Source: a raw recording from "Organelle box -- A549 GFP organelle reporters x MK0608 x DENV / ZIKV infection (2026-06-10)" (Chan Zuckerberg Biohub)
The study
Live A549 human lung adenocarcinoma cells, each well carrying one GFP organelle marker and one mCherry virus reporter, are filmed in 3D on a spinning-disk confocal. Wells combine no infection or infection by the matching virus (dengue or Zika) with MK-0608, an inhibitor of viral genome replication, or its solvent DMSO.

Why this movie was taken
It is one of 16 fields of the dengue plus 30 µM MK-0608 condition with this marker; the others are dengue plus DMSO, and uninfected cells with either treatment. It was not chosen for what it shows. Top left: GFP-TOMM20 (mitochondrial outer membrane), maximum projection that may not span the whole cell. Top right: label-free phase, one plane. Bottom left: mCherry pAL40, a dengue infection sensor; from general knowledge, such sensors are anchored in the endoplasmic reticulum and move into the nucleus when cut by the viral protease. Bottom right: merge, GFP green, mCherry magenta. Four frames, at 0, 6, 12 and 18 h after the first; filming began a few hours after virus was added (exact delay and dose not given). Scale 0.352 µm per pixel. Fixed contrast, gamma 0.7, bright parts may saturate; no bleaching, drift or focus correction. Cells can move, divide or detach unseen between frames.

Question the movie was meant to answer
In dengue-exposed cells given MK-0608, do the sensor's location and brightness, the mitochondrial network or the cells' appearance change over 18 h, and how does this compare with the other conditions?

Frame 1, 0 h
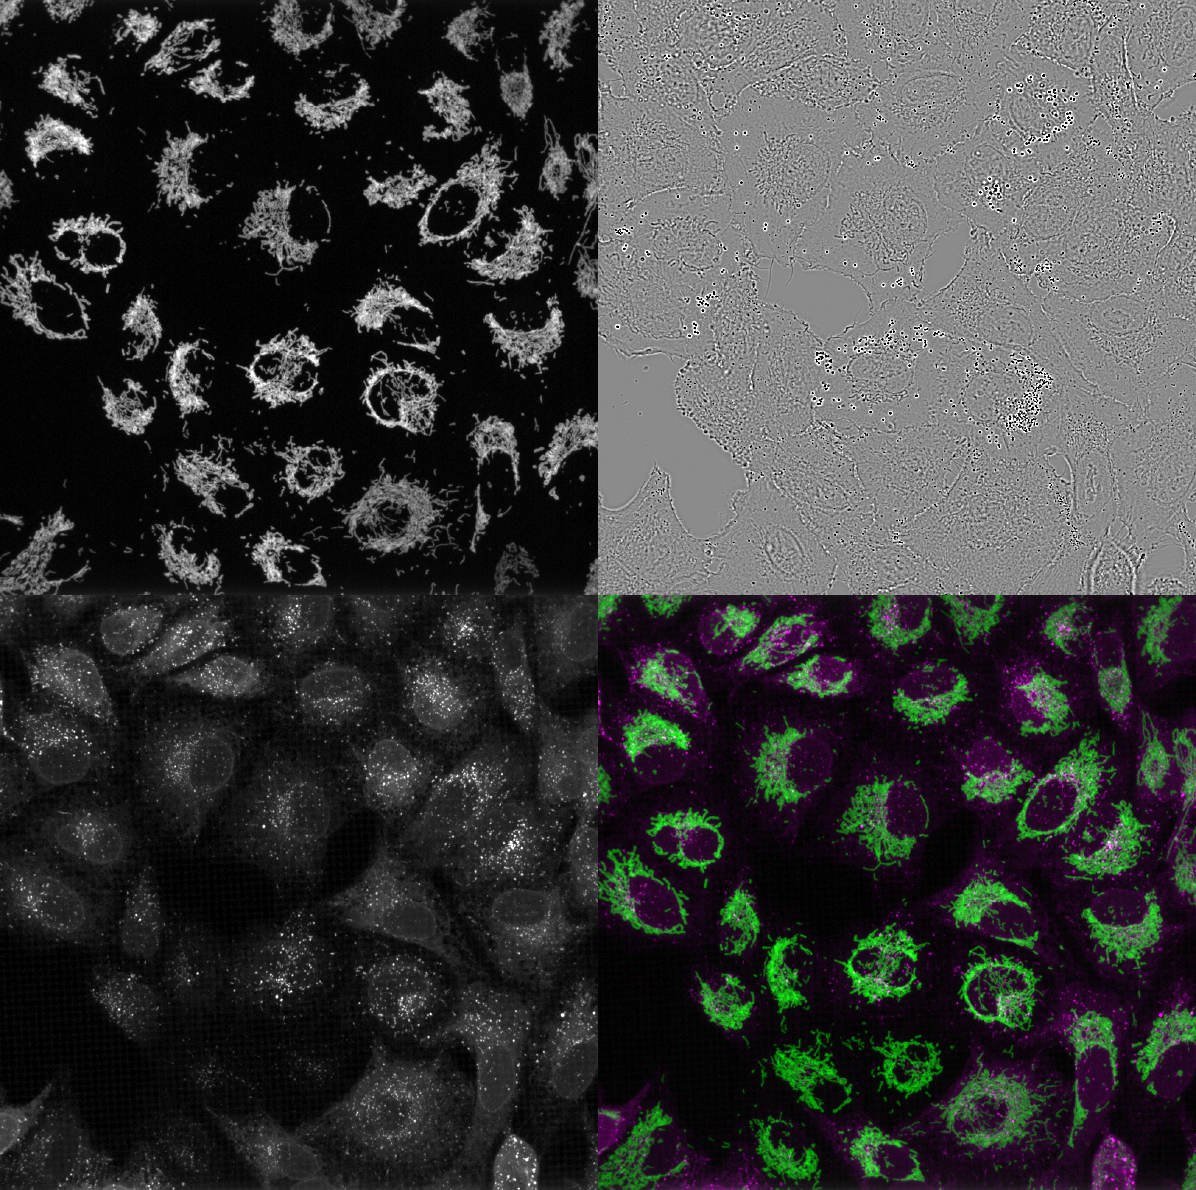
These A549 cells are a flat epithelial sheet in which two systems can be read together. GFP-TOMM20 outlines the mitochondria, whose shape reflects the balance of fusion and fission and their transport along microtubules. The pAL40 sensor should sit on the ER, where dengue translates its polyprotein and builds its replication sites; cutting by the viral NS2B-NS3 protease should send mCherry into the nucleus. MK-0608, a nucleoside analogue, blocks the viral polymerase. Incoming genomes can still be translated, but without amplification protease should stay scarce, so little nuclear shift is expected if the drug works.

At this first time point the cells look healthy: they are well spread and nearly confluent, with a few gaps. Most mitochondria form dense tubular networks, gathered in a crescent on one side of the nucleus or ringing it, with short separate pieces toward the periphery. The sensor is diffuse in the cytoplasm, varies between cells, and faintly outlines many nuclei, as an ER and nuclear-envelope pool would. Some nuclei match or slightly exceed their surroundings, but no widespread strong nuclear accumulation is evident. The bright perinuclear puncta are probably lysosomal or aggregated mCherry. Some cells also hold clusters of refractile granules, perhaps lipid droplets or vacuoles. Nothing here identifies which cells are infected.

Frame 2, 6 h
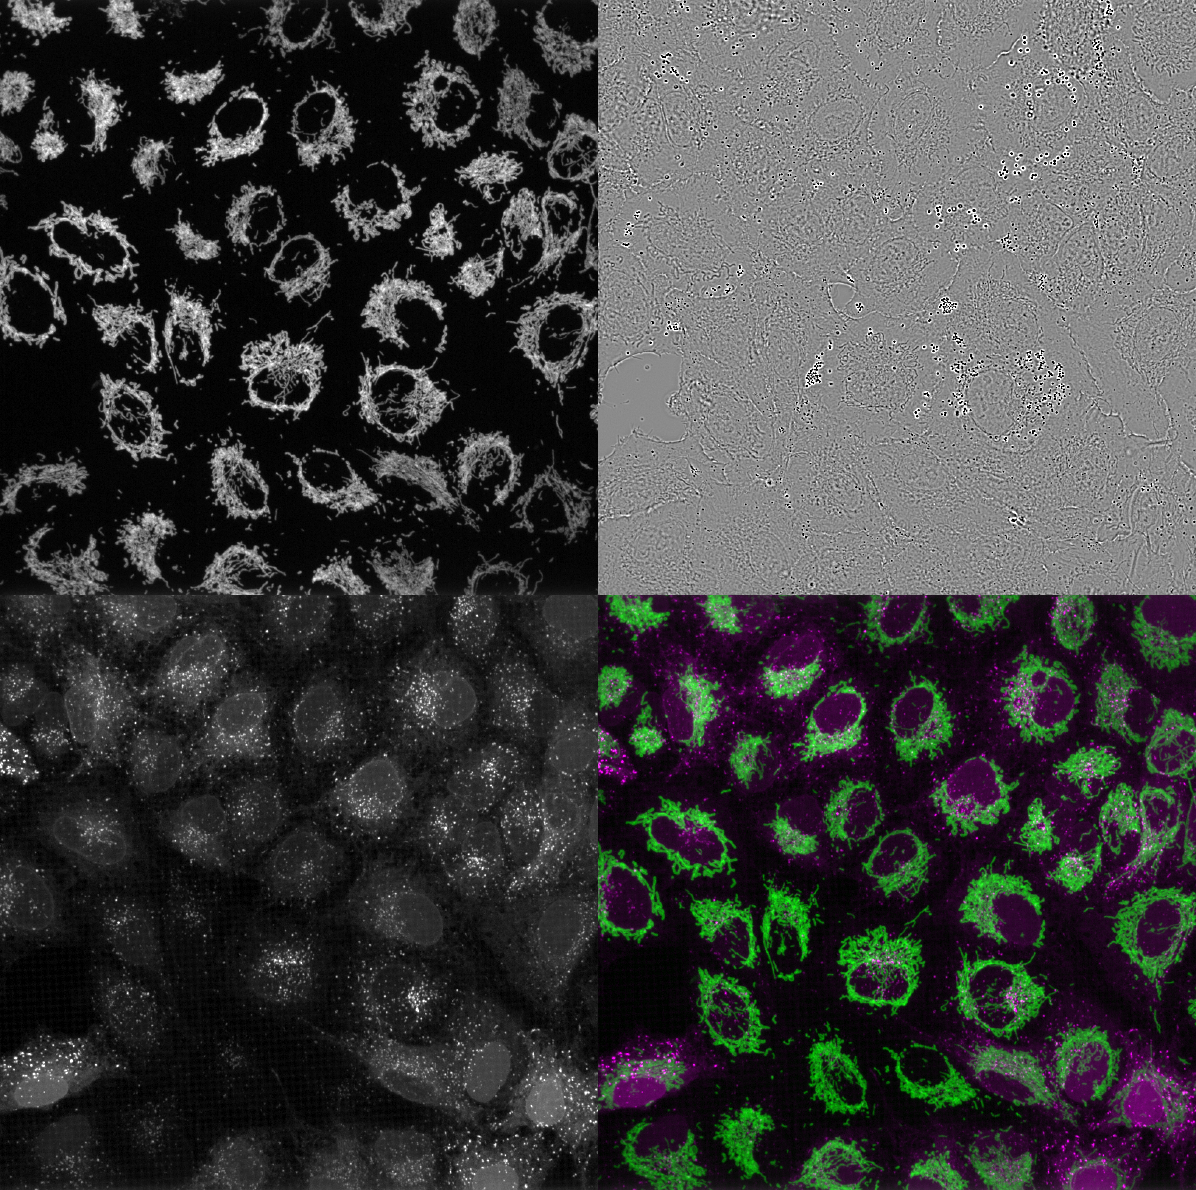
The sheet is closing its gaps: cells have spread or migrated into the central opening, leaving little more than a smaller space at the left edge. The field also looks more crowded, with several small neighbours carrying compact mitochondrial networks. Some may be recent daughters, although no division was caught.

Mitochondria remain tubular and perinuclear. More networks now encircle the nucleus, but there is no widespread fragmentation, swelling or collapse, so fusion-fission balance has not visibly shifted.

The sensor is changing in a minority of cells. About four nuclei, all near the bottom, now stand out above their cytoplasm, by roughly twofold in those fully in view. This is probably early cleavage, by protease translated from incoming genomes or from residual replication; high expression may make it easiest to see here, since bright cells were already present at these edges. Slow background cleavage is a weaker explanation, because two uninfected fields, one per treatment, show no such filled nuclei at 6 h. In two infected DMSO fields, by contrast, about half the cells or more already have filled nuclei. Most cells here still hold dim, diffuse sensor, so cleavage is lagging behind the untreated infection, as a slowed replication cycle would predict.

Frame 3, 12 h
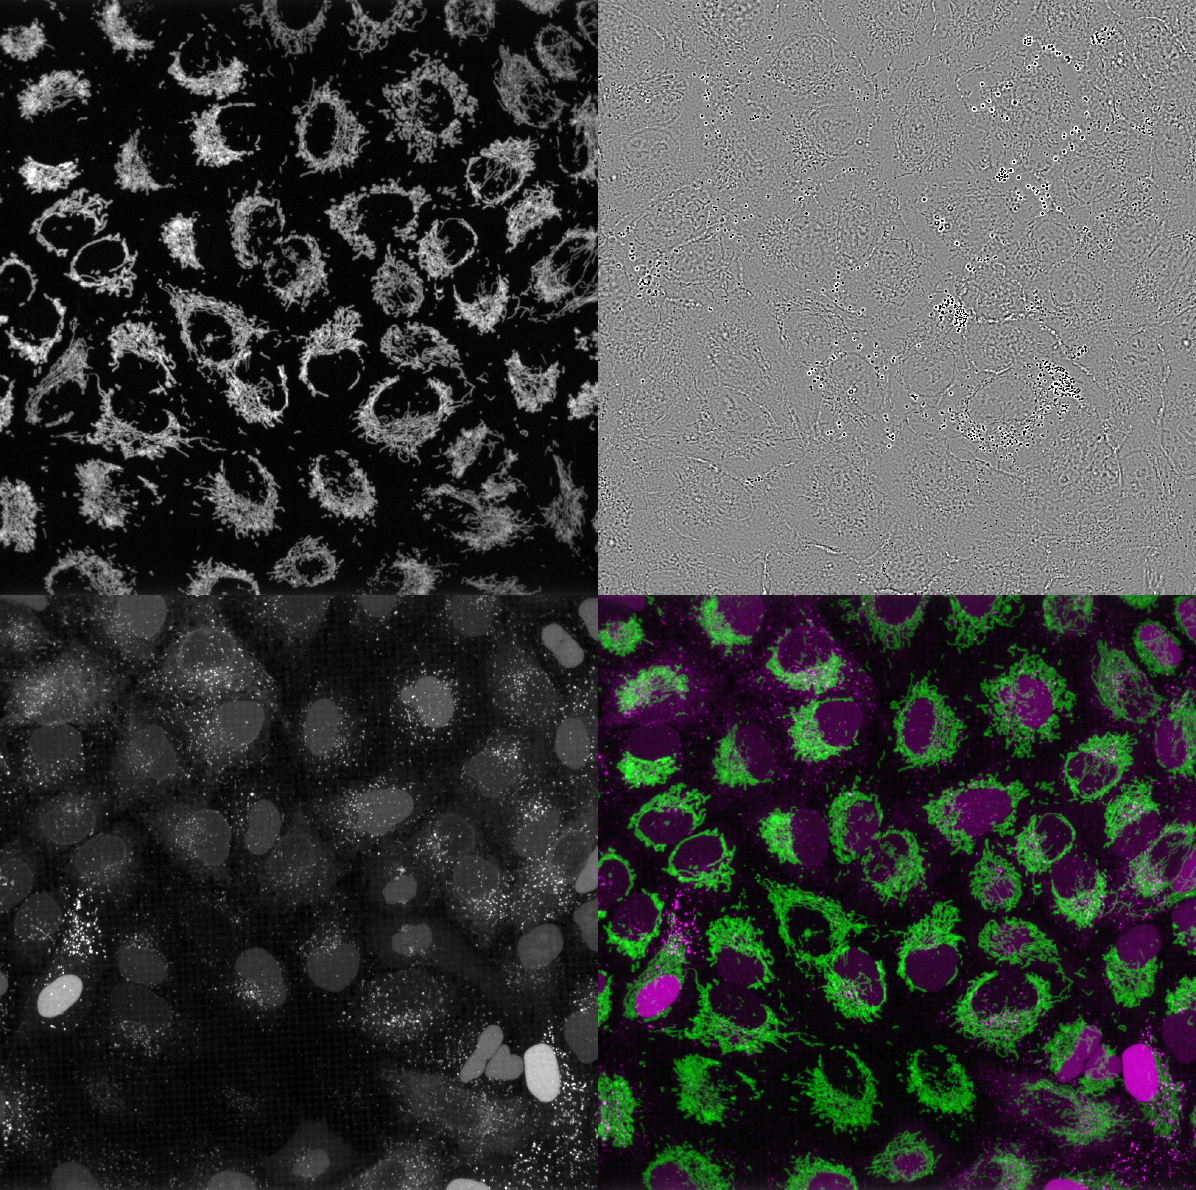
The sensor has moved toward nuclei across much of the sheet, not only in the minority seen at 6 h. Many nuclei are now evenly filled ovals, typically about threefold above their cytoplasm, while two in the lower part of the field are very bright. This is what released mCherry entering nuclei would look like, so the low-cleavage outcome expected under MK-0608 is now less secure. Uninfected fields, with or without drug, still show diffuse sensor at 12 h, so viral protease is the likely cutter, made from incoming genomes or by incompletely blocked replication. Infected DMSO fields are further on, with nearly all nuclei filled about tenfold above a cleared cytoplasm; the treated cells resemble those fields 6 h earlier. Sensor expression differs between cells, so the brightest nuclei need not hold the most protease.

Three cells have small nuclei inside an evenly filled cytoplasm, two of them neighbours. They have probably just divided, with freed mCherry still being reimported after nuclear-envelope breakdown.

The mitochondria do not follow the sensor shift. Most networks remain tubular and perinuclear, with shorter, beaded pieces in one large cell near the top. The cells have also closed the remaining gap, without widespread rounding or loss, so the nuclear signal is not accompanied by overt cytopathic damage.

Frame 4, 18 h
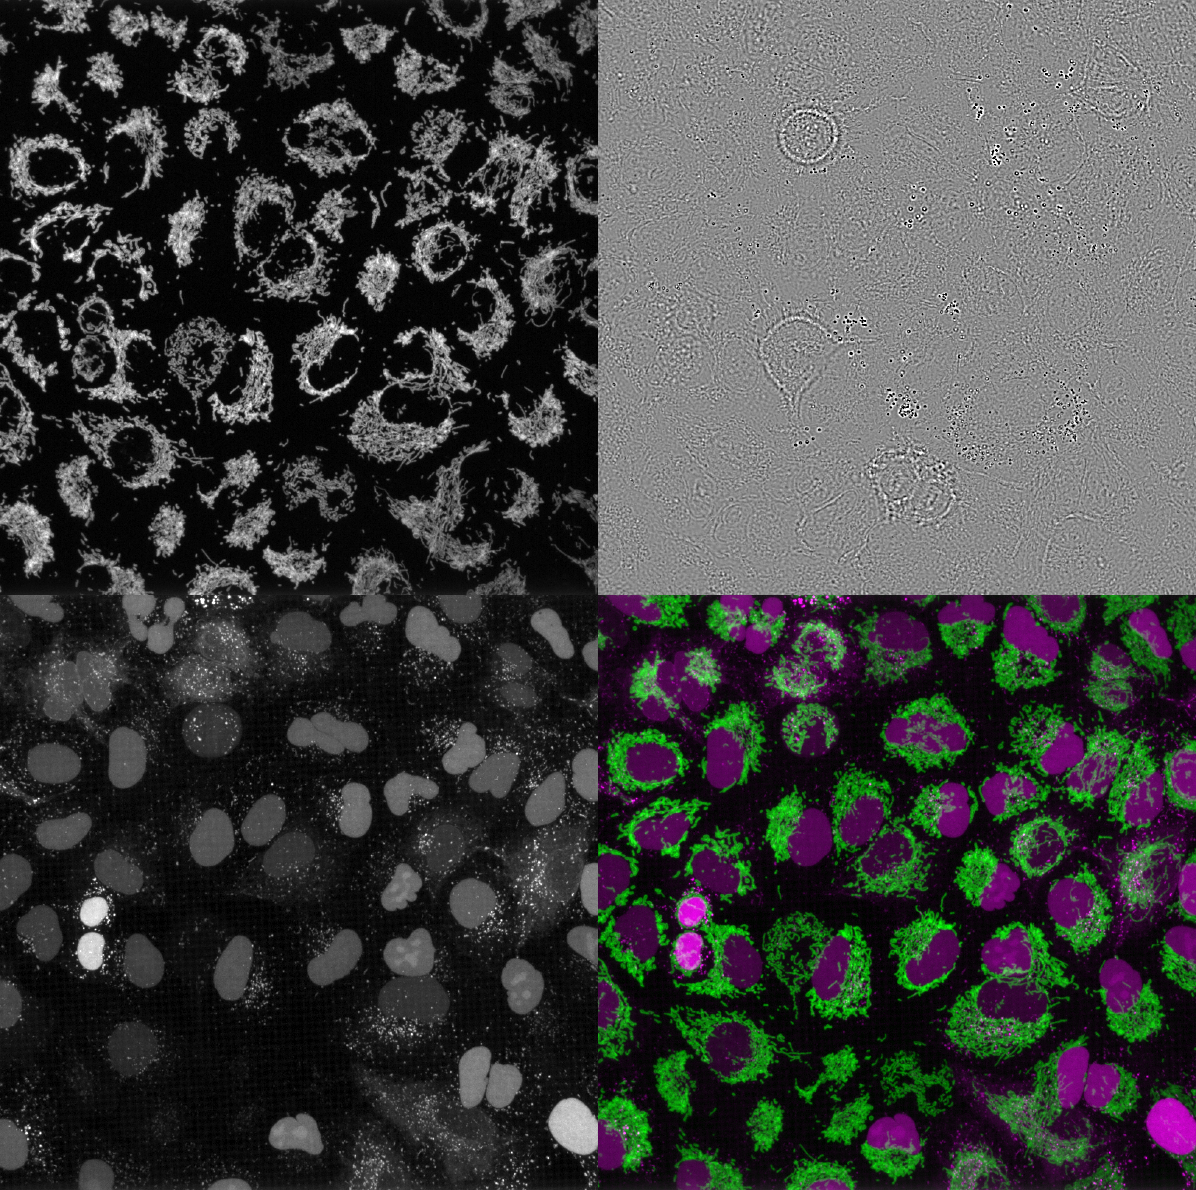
The sensor has moved further into nuclei across most of the sheet: most now outshine a cleared cytoplasm, by about tenfold, with only a few cells still diffuse. Because mCherry is probably long-lived, this reports cumulative cleavage and need not mean rising protease. Uninfected fields stay diffuse even now, so infection is the likely cause. The treated cells have reached about where infected DMSO fields stood at 12 h, so MK-0608 seems to delay sensor cleavage rather than prevent it, although each condition is one well.

Roughly a third of nuclei are now lobed or indented, more conspicuously than at 12 h. Infected DMSO nuclei are at least as lobed, which argues against the drug as the main cause; crowding, overlap, faulty mitosis or viral remodelling remain possible. In about four nuclei the sensor also fills brighter internal bodies, probably nucleoli. The very bright left-hand nucleus appears replaced by a small bright pair, each about half its area and ringed by mitochondria, probably daughters of an unseen division. Phase now shows a round cell with diffuse sensor and peripheral mitochondria, perhaps mitotic; a teardrop-shaped cell; and a raised pair, each with its own nucleus, perhaps newly divided. Early death is not excluded, but single rounded cells also occur in uninfected wells.

Mitochondria stay mostly tubular, with short, clumped pieces and occasional rings in a few left-hand cells. Neither general fragmentation nor widespread cell loss accompanies the nuclear shift.

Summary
These A549 cells report two systems: GFP-TOMM20 outlines mitochondria balancing fusion and fission, while pAL40 should release mCherry from the ER to the nucleus when dengue protease cuts it. MK-0608 should block genome amplification, leaving only protease translated from incoming genomes. At 0 h the sensor was mostly cytoplasmic, with perinuclear puncta and little strong nuclear signal. By 6 h about four nuclei outshone their cytoplasm; by 12 h many did, typically about threefold; by 18 h most did, about tenfold, with cleared cytoplasm, and roughly a third of nuclei were lobed or indented. Infected DMSO fields made the same shift about 6 h sooner, and uninfected fields did not make it. The cells meanwhile closed their gaps by 12 h and became more crowded, probably partly by proliferation. Mitochondria stayed largely tubular and perinuclear, with local short or clumped pieces but no general collapse. The likeliest reading is viral cleavage of the sensor that the drug slowed but did not stop.

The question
Largely answered, within a few fields. The sensor changes location: cytoplasmic at 0 h, nuclear in a few cells at 6 h, in many at 12 h and in most at 18 h; a second field of this well follows a similar course. Nuclei brighten, which concentration of released mCherry could largely explain, since summed sensor signal over the filling field rose only by about a third. In two infected DMSO fields, filled nuclei were already common at 6 h and nearly universal at 12 h, so treated cells lag by roughly 6 h. One uninfected field with DMSO and one with MK-0608 stayed diffuse for 18 h, so neither background cleavage nor the drug alone explains the shift. In other work a similar sensor entered nuclei from about 8 h after dengue infection and not in mock cells [PMC9640912]. MK-0608 halves dengue replication at about 5–15 µM [PMC4862633], so 30 µM could leave residual replication; protease from incoming genomes may contribute. Mitochondria show no consistent change over time or between conditions, although dengue protease can cut mitofusins in other work [PMC4696832]. A few rounded cells at 18 h are not specific, since they also occur without virus. One well per condition was compared, so differences in virus dose or density between wells remain possible.

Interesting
1. MK-0608 appears to delay the reporter by about one frame interval. Slowed amplification would take longer to reach a protease level that clears the sensor, and a cumulative reporter could then nearly catch up despite much less virus. Confidence is moderate for the delay, low for its mechanism. Test: a dose series in replicate wells, imaged every 30 minutes, with viral RNA and NS3 measured alongside.

2. Lobed nuclei are conspicuous at 18 h in infected cells, and at least as common with DMSO, so the drug is not needed. Perinuclear viral membranes, faulty mitosis or crowding could deform them; some uninfected nuclei also look lobed, and their faint outlines limit the comparison. Confidence in an infection effect is low. Test: stain lamin, DNA and dsRNA or NS3 in all four conditions.

3. Cells carrying cleaved sensor probably still divide. At 12 h three cells with small nuclei had mCherry spread evenly through the cytoplasm, and at 18 h a very bright nucleus seemed replaced by two of about half its area. Inheritance would blur the link between signal and current protease activity. Confidence is moderate. Test: lineage tracking with a photoconvertible sensor, then NS3 staining.

